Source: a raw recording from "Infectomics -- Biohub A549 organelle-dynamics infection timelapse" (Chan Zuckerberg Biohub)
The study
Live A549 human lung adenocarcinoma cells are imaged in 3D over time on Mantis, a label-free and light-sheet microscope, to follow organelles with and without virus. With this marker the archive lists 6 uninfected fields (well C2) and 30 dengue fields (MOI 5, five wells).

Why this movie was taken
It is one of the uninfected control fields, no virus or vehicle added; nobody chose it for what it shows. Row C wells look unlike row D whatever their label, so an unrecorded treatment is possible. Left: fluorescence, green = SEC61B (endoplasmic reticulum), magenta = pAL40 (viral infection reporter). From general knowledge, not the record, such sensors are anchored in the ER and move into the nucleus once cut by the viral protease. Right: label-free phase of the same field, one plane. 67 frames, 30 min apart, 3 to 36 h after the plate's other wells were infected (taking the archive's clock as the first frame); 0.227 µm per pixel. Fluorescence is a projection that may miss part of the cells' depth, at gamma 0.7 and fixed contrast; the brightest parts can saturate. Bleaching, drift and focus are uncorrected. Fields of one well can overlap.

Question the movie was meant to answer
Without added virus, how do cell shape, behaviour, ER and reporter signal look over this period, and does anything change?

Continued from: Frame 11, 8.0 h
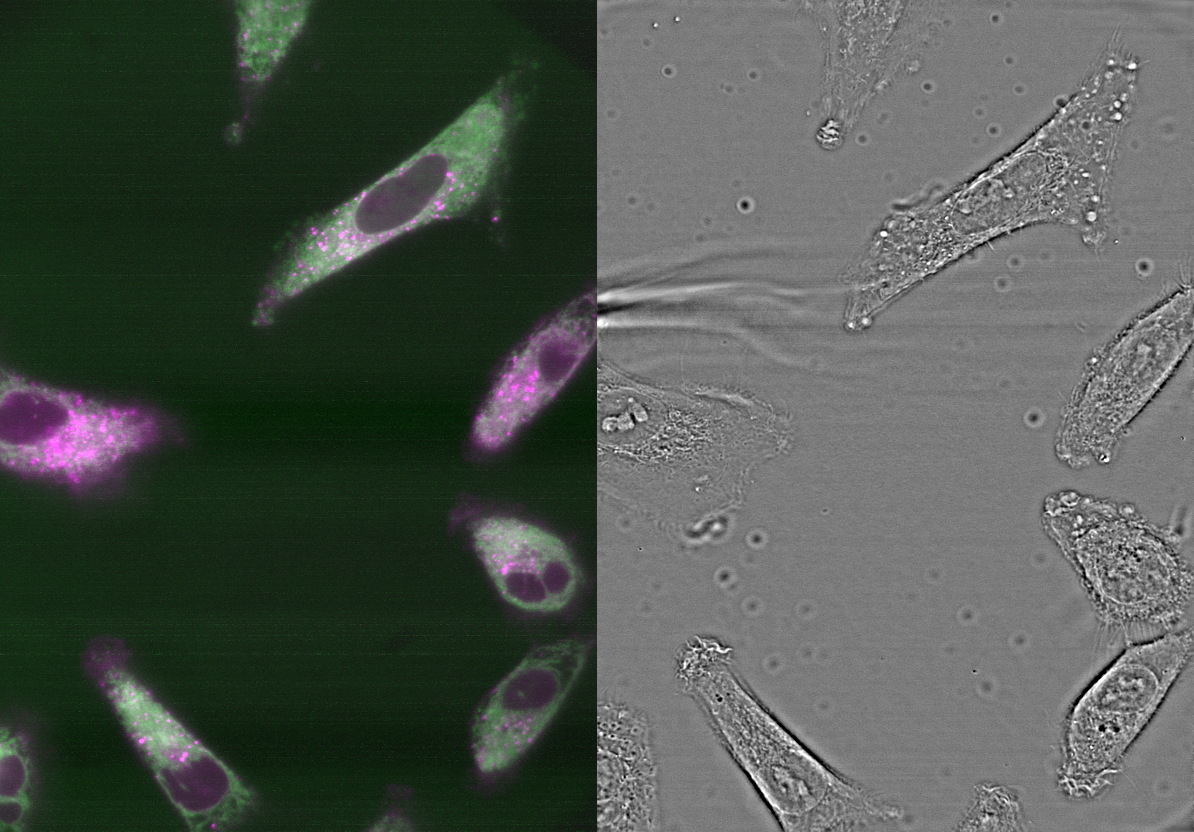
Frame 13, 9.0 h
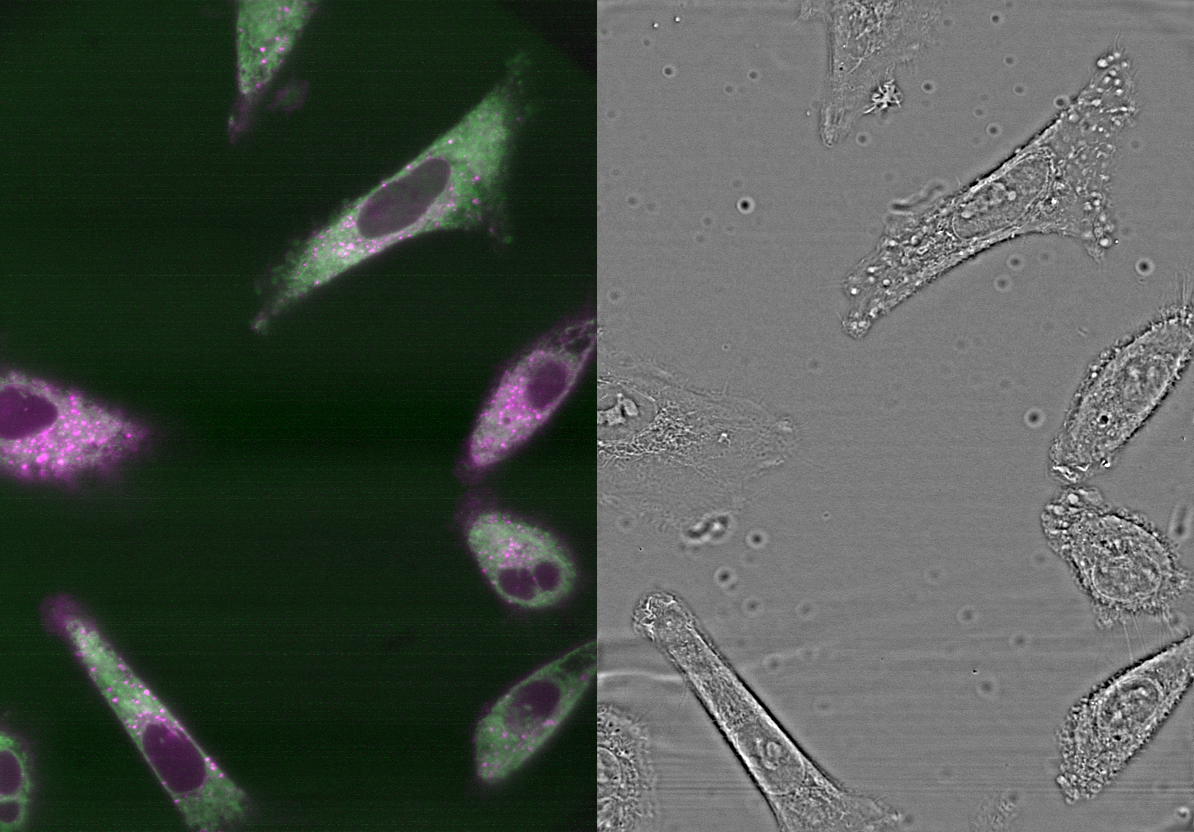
The lower cell is still extending, but its front is outrunning its body. The SEC61B-poor tip advanced about 12 µm, faster in the first half hour, then slower and veering. The nucleus followed by about 6 µm and lengthened as the cell body narrowed, while the rear adhesion stayed put. Tension between front and tail is probably squeezing the nucleus. Reporter puncta have spread from their cluster ahead of the nucleus along the cell's sides, as motile vesicles could.

The top cell has opened a second front: a ruffle with faint reporter and little SEC61B has grown out of its flank while the old tip thins. This resembles the reporter-rich cell's earlier turn. That cell's arm has now stalled, and its nucleus has slipped back about 2 µm.

The side-edge cell advanced into the compact cell's blebbing front and now touches it; whether they adhere or repel is unclear. The spindle cell holds its outline. Puncta look dimmer in several cells, so bleaching or focus may contribute, and no nucleus clearly gains reporter.

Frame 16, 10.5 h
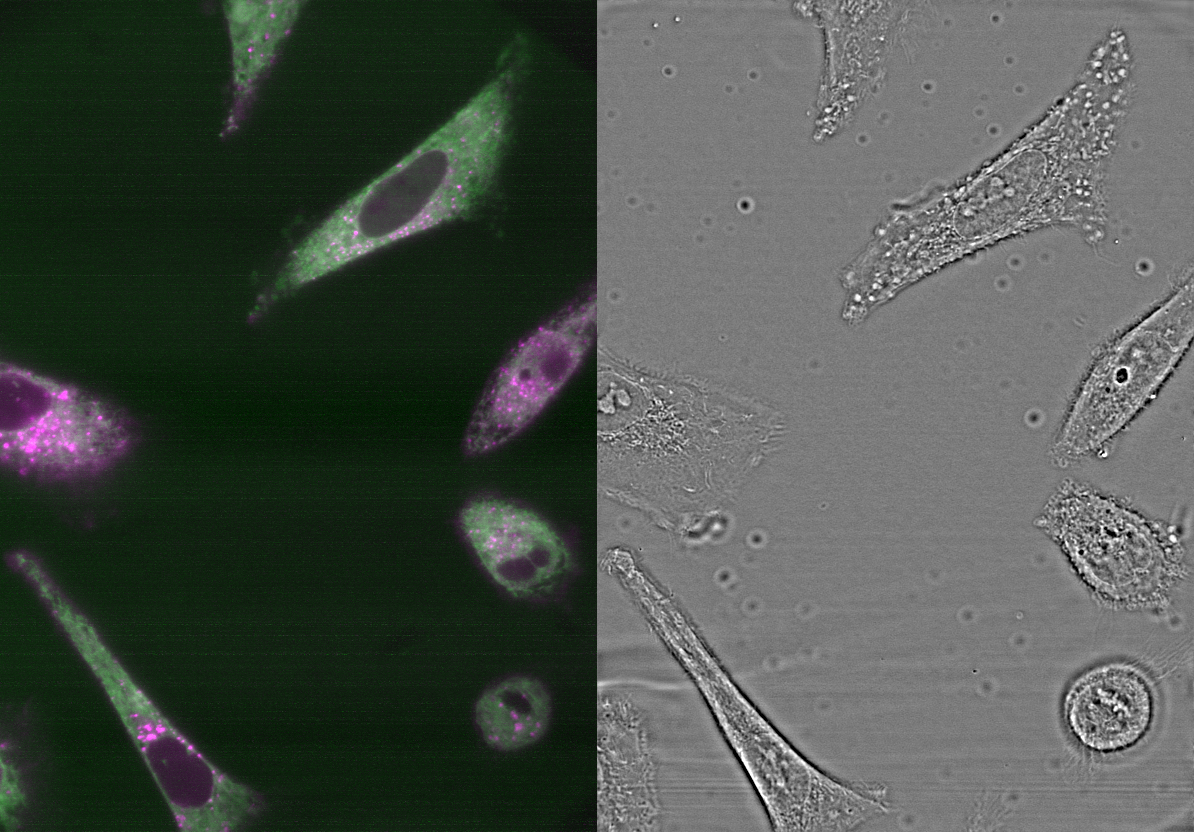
The compact cell's neighbour is rounding up, most likely to divide. It first shortened and pulled in its ruffled end while its nucleus shrank to a small, irregular, darker gap. In the last half hour it became a smooth sphere about 17 µm wide, with fibres still anchored at its former margin. The gap excludes SEC61B and reporter and lies beside granular phase material, as condensed chromosomes would, so the nuclear envelope has probably broken down. Without blebs or fragmentation, death looks less likely, but only anaphase or daughters would settle it. Mitosis is expected in a proliferating uninfected line.

The side-edge and compact cells have parted after over an hour in contact. Both facing protrusions collapsed, consistent with contact inhibition of locomotion.

The lower cell's front advanced about 14 µm, then slowed and thinned, while its nucleus first followed and then slid back, ending about 3 µm behind where it began, and reporter puncta regathered ahead of it. The top cell's flank ruffle vanished by 9.5 h, so my "second front" was transient. No intact nucleus clearly gains reporter.

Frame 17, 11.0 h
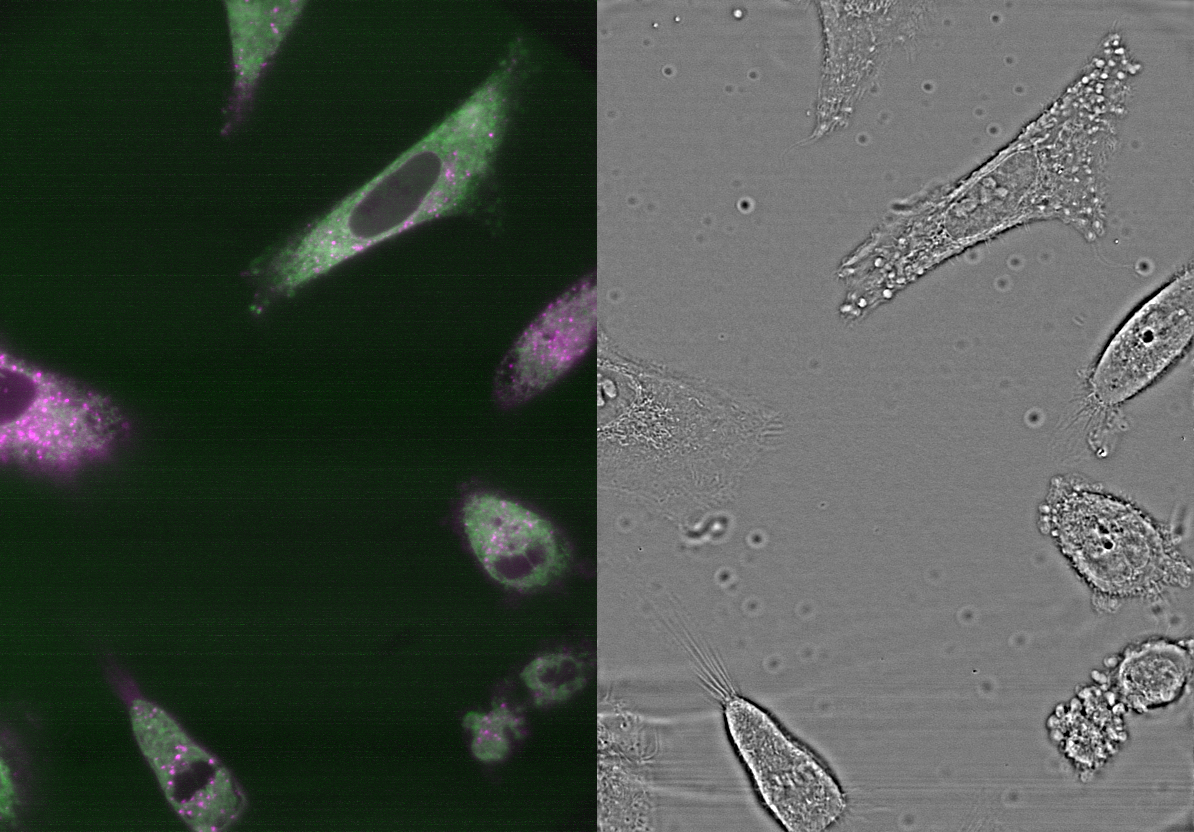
The neighbour has most likely divided: within half an hour its sphere has become two touching bodies whose sizes together roughly match it. The upper one is smooth, with SEC61B around a dark central gap; the lower one blebs violently and shows no clear nucleus. Blebbing is common as daughters exit mitosis, when the cortex contracts strongly, but its one-sidedness leaves apoptosis of one daughter, or of the whole cell, possible. Re-spreading would settle it.

The lower cell is probably entering mitosis too. Its body margin has snapped back by about 40 µm, leaving a fan of retraction fibres and a faint reporter-positive, SEC61B-poor stub, while the body thickened. Its oval nucleus became a smaller, irregular, darker gap, as the neighbour's did, suggesting envelope breakdown.

The side-edge cell has withdrawn roughly 10 µm further from the compact cell, still tethered by fibres, extending their repulsion. The compact cell keeps both nuclear profiles. Where nuclei remain distinct, they show no clear reporter gain.

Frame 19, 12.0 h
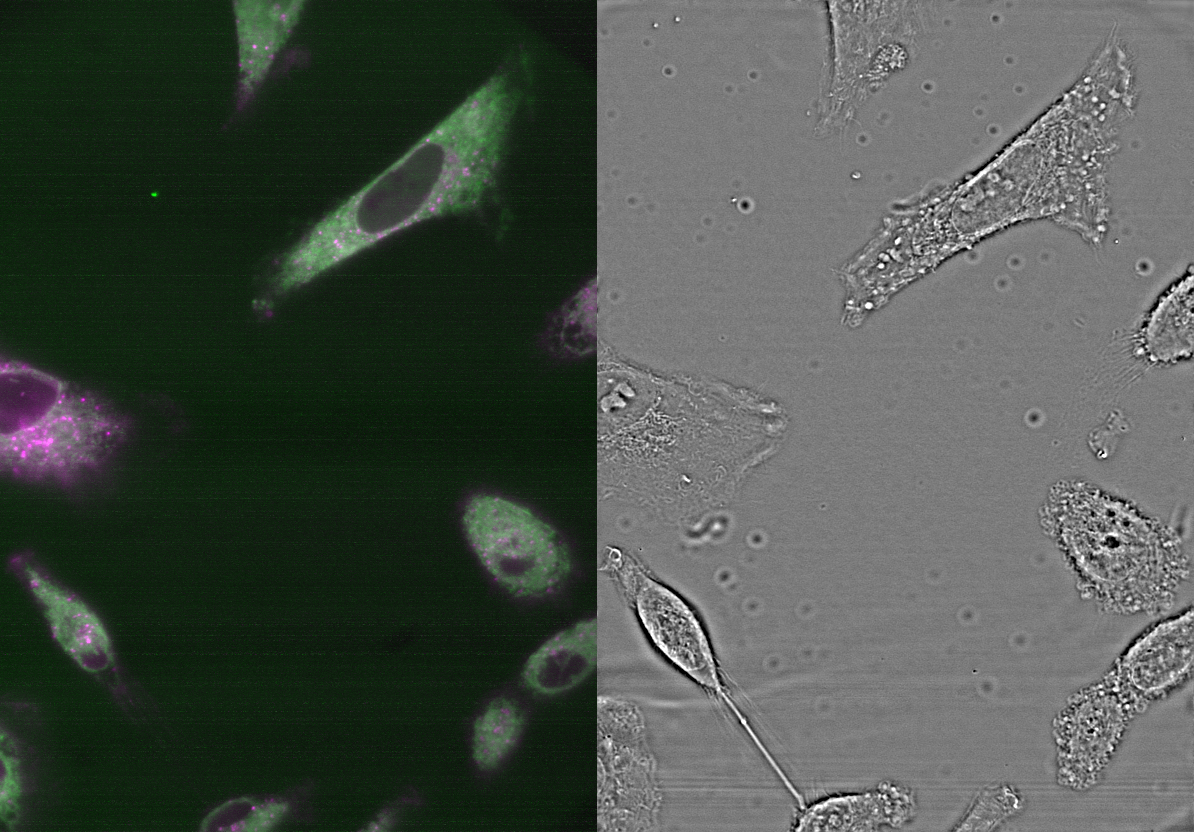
The lower cell has divided, confirming the mitosis reading. By 11.5 h it was two smooth bodies joined at a narrow waist, and by 12.0 h SEC61B outlines a nucleus in each daughter, so the nuclear envelopes have re-formed. The upper daughter then moved about 35 µm in half an hour, back along ground the mother had abandoned, probably using adhesions and retraction fibres left there. A thread of about 33 µm still links the sisters, probably a stretched intercellular bridge, so abscission looks incomplete. The daughter's nucleus sits at its rear, with reporter puncta clustered ahead of it.

The neighbour's division is confirmed too. Its two bodies survived: blebbing had stopped by 11.5 h, and SEC61B now lines a folded, re-formed nucleus in the upper one, although the lower one stays small with its nucleus obscured.

The compact cell's nuclear profiles have been largely masked by SEC61B signal, perhaps a depth effect. The side-edge cell has nearly left, leaving only retraction fibres. The reporter-rich cell's nucleus shows some reporter haze, but at about half the level of its cytoplasm.

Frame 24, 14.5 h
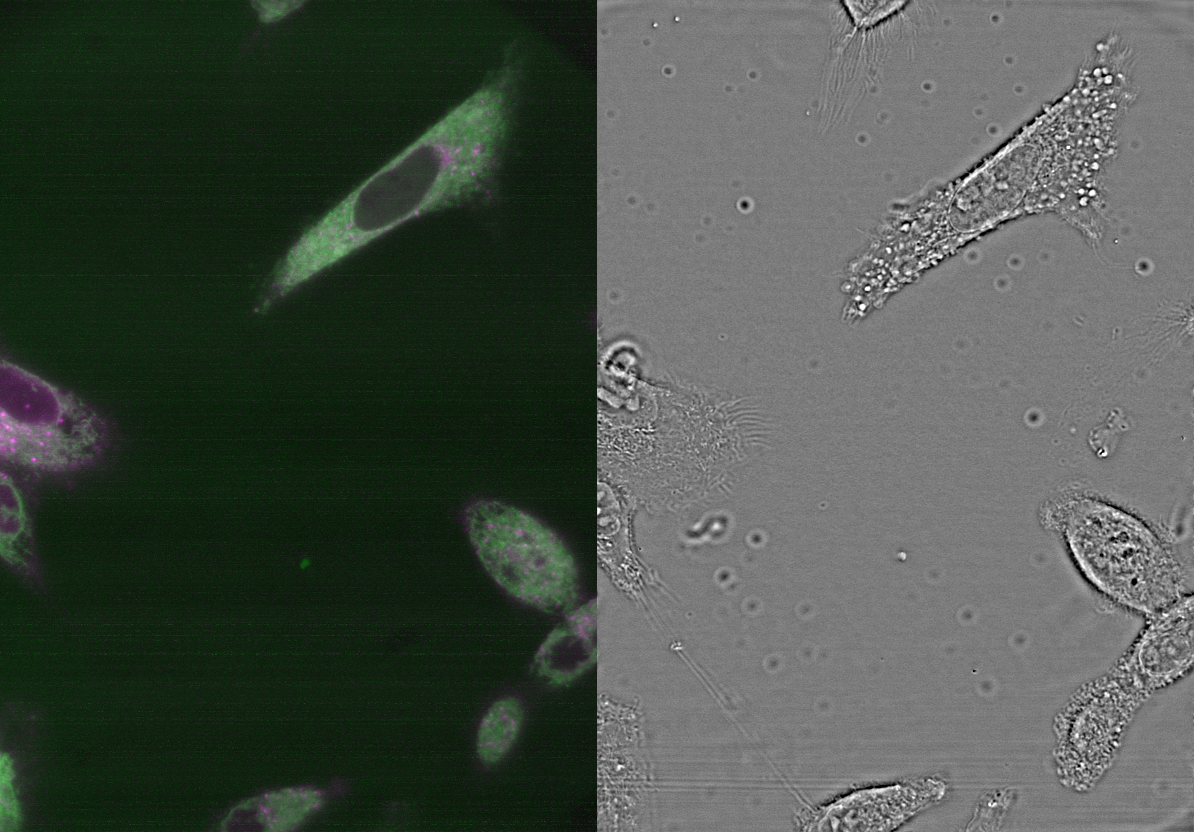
The sisters from the lower cell's division are crawling apart, and the thick tether between them has given way to fine threads. The upper daughter kept climbing until it abutted the reporter-rich cell and largely left the field; its ER-bearing tail pulled in between 14.0 and 14.5 h. Beaded fibres still trace a path about 60 µm back toward its sister, which has pushed its opposite end forward. Abscission is plausible, but a residual bridge cannot be told from retraction fibres.

The reporter-rich cell's front had already collapsed by 12.5 h, before that contact, so contact inhibition did not trigger it. A granular round body now sits against this cell, possibly dead-cell debris from outside the field. The top cell snapped back about 20 µm after 14.0 h, from tail release or mitotic rounding. The neighbour's lower daughter now shows a nucleus-like outline in phase, strengthening the division reading, while the compact cell has re-contacted the upper daughter.

The spindle cell stays put but has more bright granules, possibly lipid droplets. In the reporter-rich cell, cytoplasmic reporter fades faster than nuclear reporter, so the nuclear level rises from about half to about 0.6 of the cytoplasm without any absolute gain.

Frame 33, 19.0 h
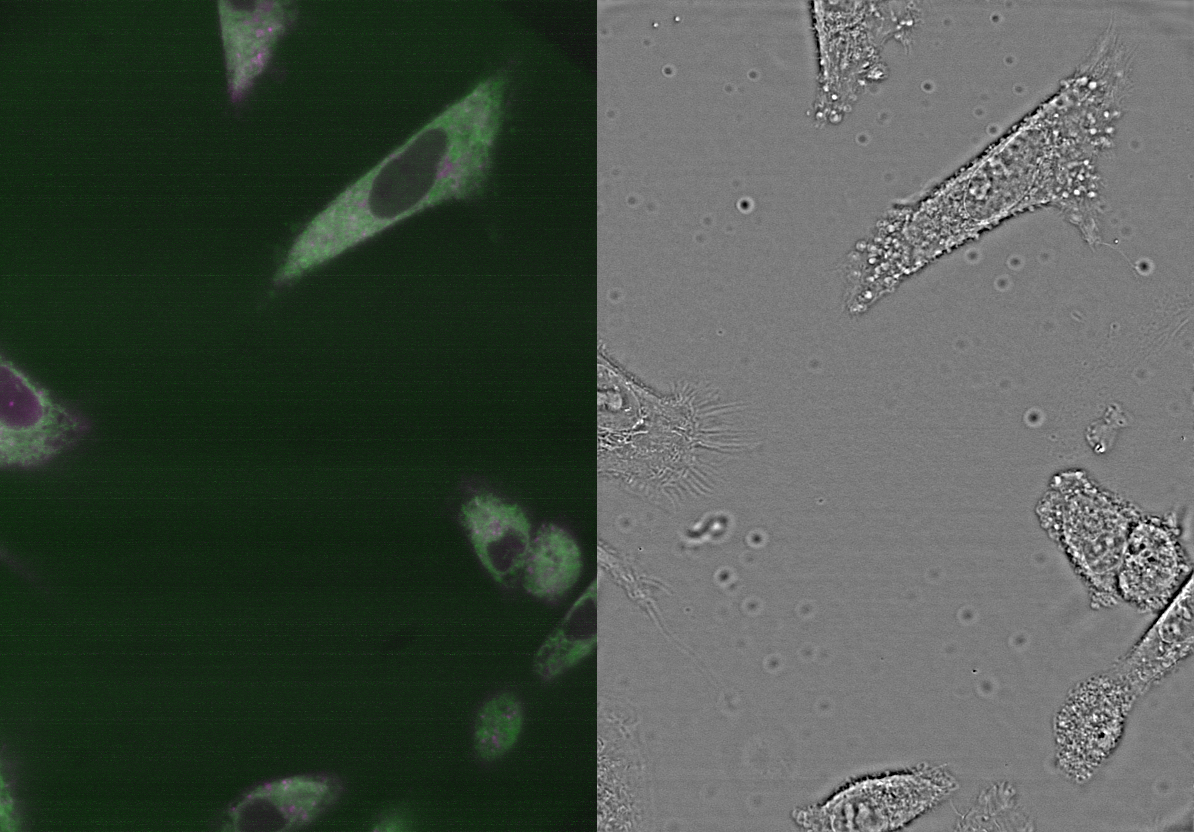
The compact cell has divided, the third division inferred in this field, so proliferation continues without added virus. Its separate nuclear voids were visible again at 15.0 h, supporting a depth effect in the earlier masking. By 17.0 h it had rounded into a sphere about 17 µm wide, still tethered by fibres. At 17.5 h one end blebbed, probably from cortical contraction during mitotic exit, and by 18.0 h there were two bodies. They are now respreading in contact. SEC61B outlines a nucleus in one daughter but not clearly in the other, so binucleation versus lobing stays unresolved.

The top cell, or a daughter of it, re-extended by 15.5 h over its abandoned fibres, its tip covered in blebs, and then slowed; rounding followed by blebbing re-spreading fits mitosis, but the cell body was out of view. The spindle cell keeps its broad outline, but its nucleus has moved about 4 µm toward the broad end and ER has receded from both tips.

Reporter in the reporter-rich nucleus now reaches about 0.8 of its dimmed cytoplasm. SEC61B is almost absent there, so out-of-focus ER cannot explain it; a small uncleaved or leaked nuclear pool is likelier, and its absolute signal is still falling, unlike accumulation after cleavage.

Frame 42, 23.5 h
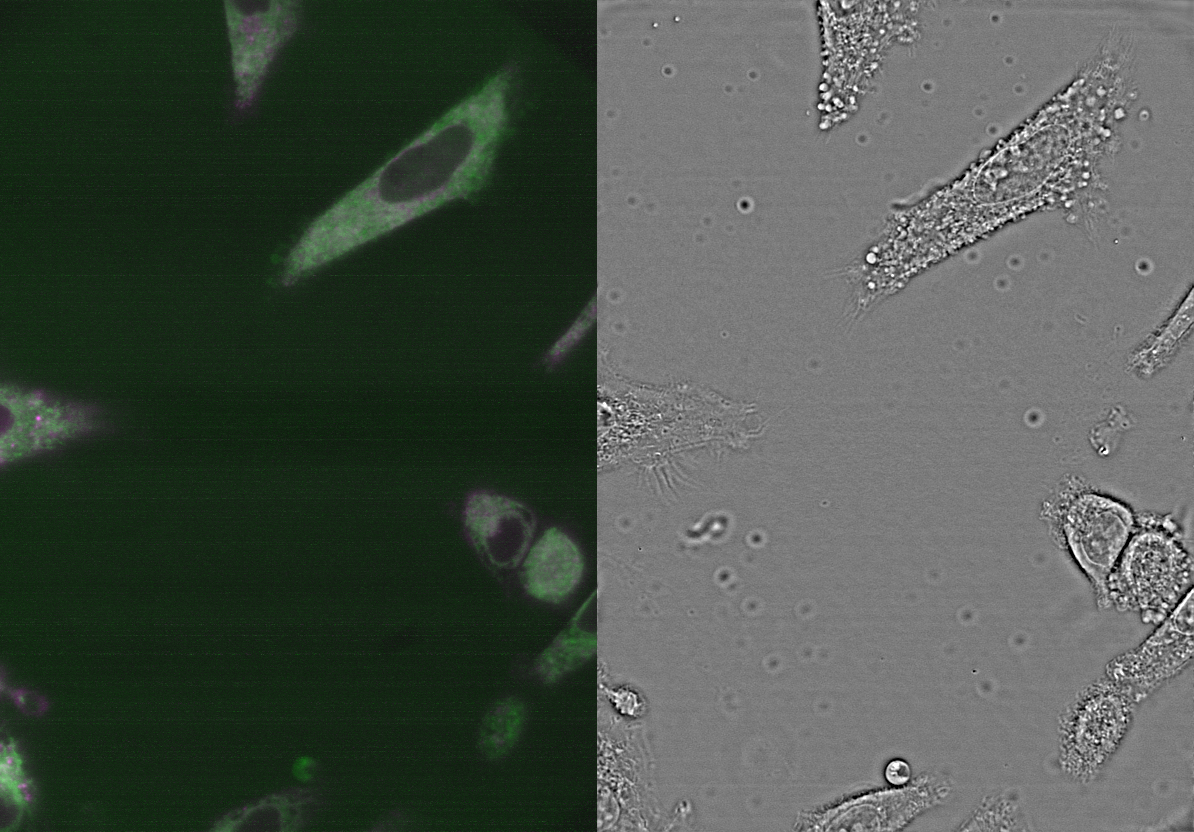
The reporter-rich cell is trying a new direction without its body following. It drew in slightly by 20.0 h, then sent out a thin reporter-positive, SEC61B-poor process from its retraction-fibre fan. ER entered this process by 22.0 h and then partly withdrew, leaving a blunt lobe, while the nucleus slid several micrometres back, largely out of the field. Adhesion at the tip was probably too weak to pull the body forward.

The compact cell's daughters stay small and touching, but both now have visible nuclei. The upper one's is indented and ringed by SEC61B. The lower one briefly showed two dark profiles divided by an SEC61B partition at 20.0–20.5 h, like its mother, before domed cytoplasm hid them. That division repeated this nuclear form, so a lobed or segmented nucleus is a strong alternative to simple binucleation.

At the lower side edge, a flat cell rounded on retraction fibres at 19.5–20.0 h and had re-spread by 20.5 h, probably another mitosis, though most of it is out of view. The spindle cell's nucleus has narrowed slightly and shifted about 4 µm more toward the broad end, where a corner process retracted. A narrow, SEC61B-poor process has entered from the side.

The reporter-rich nucleus keeps its haze, with one lasting spot, but shows no progressive rise.

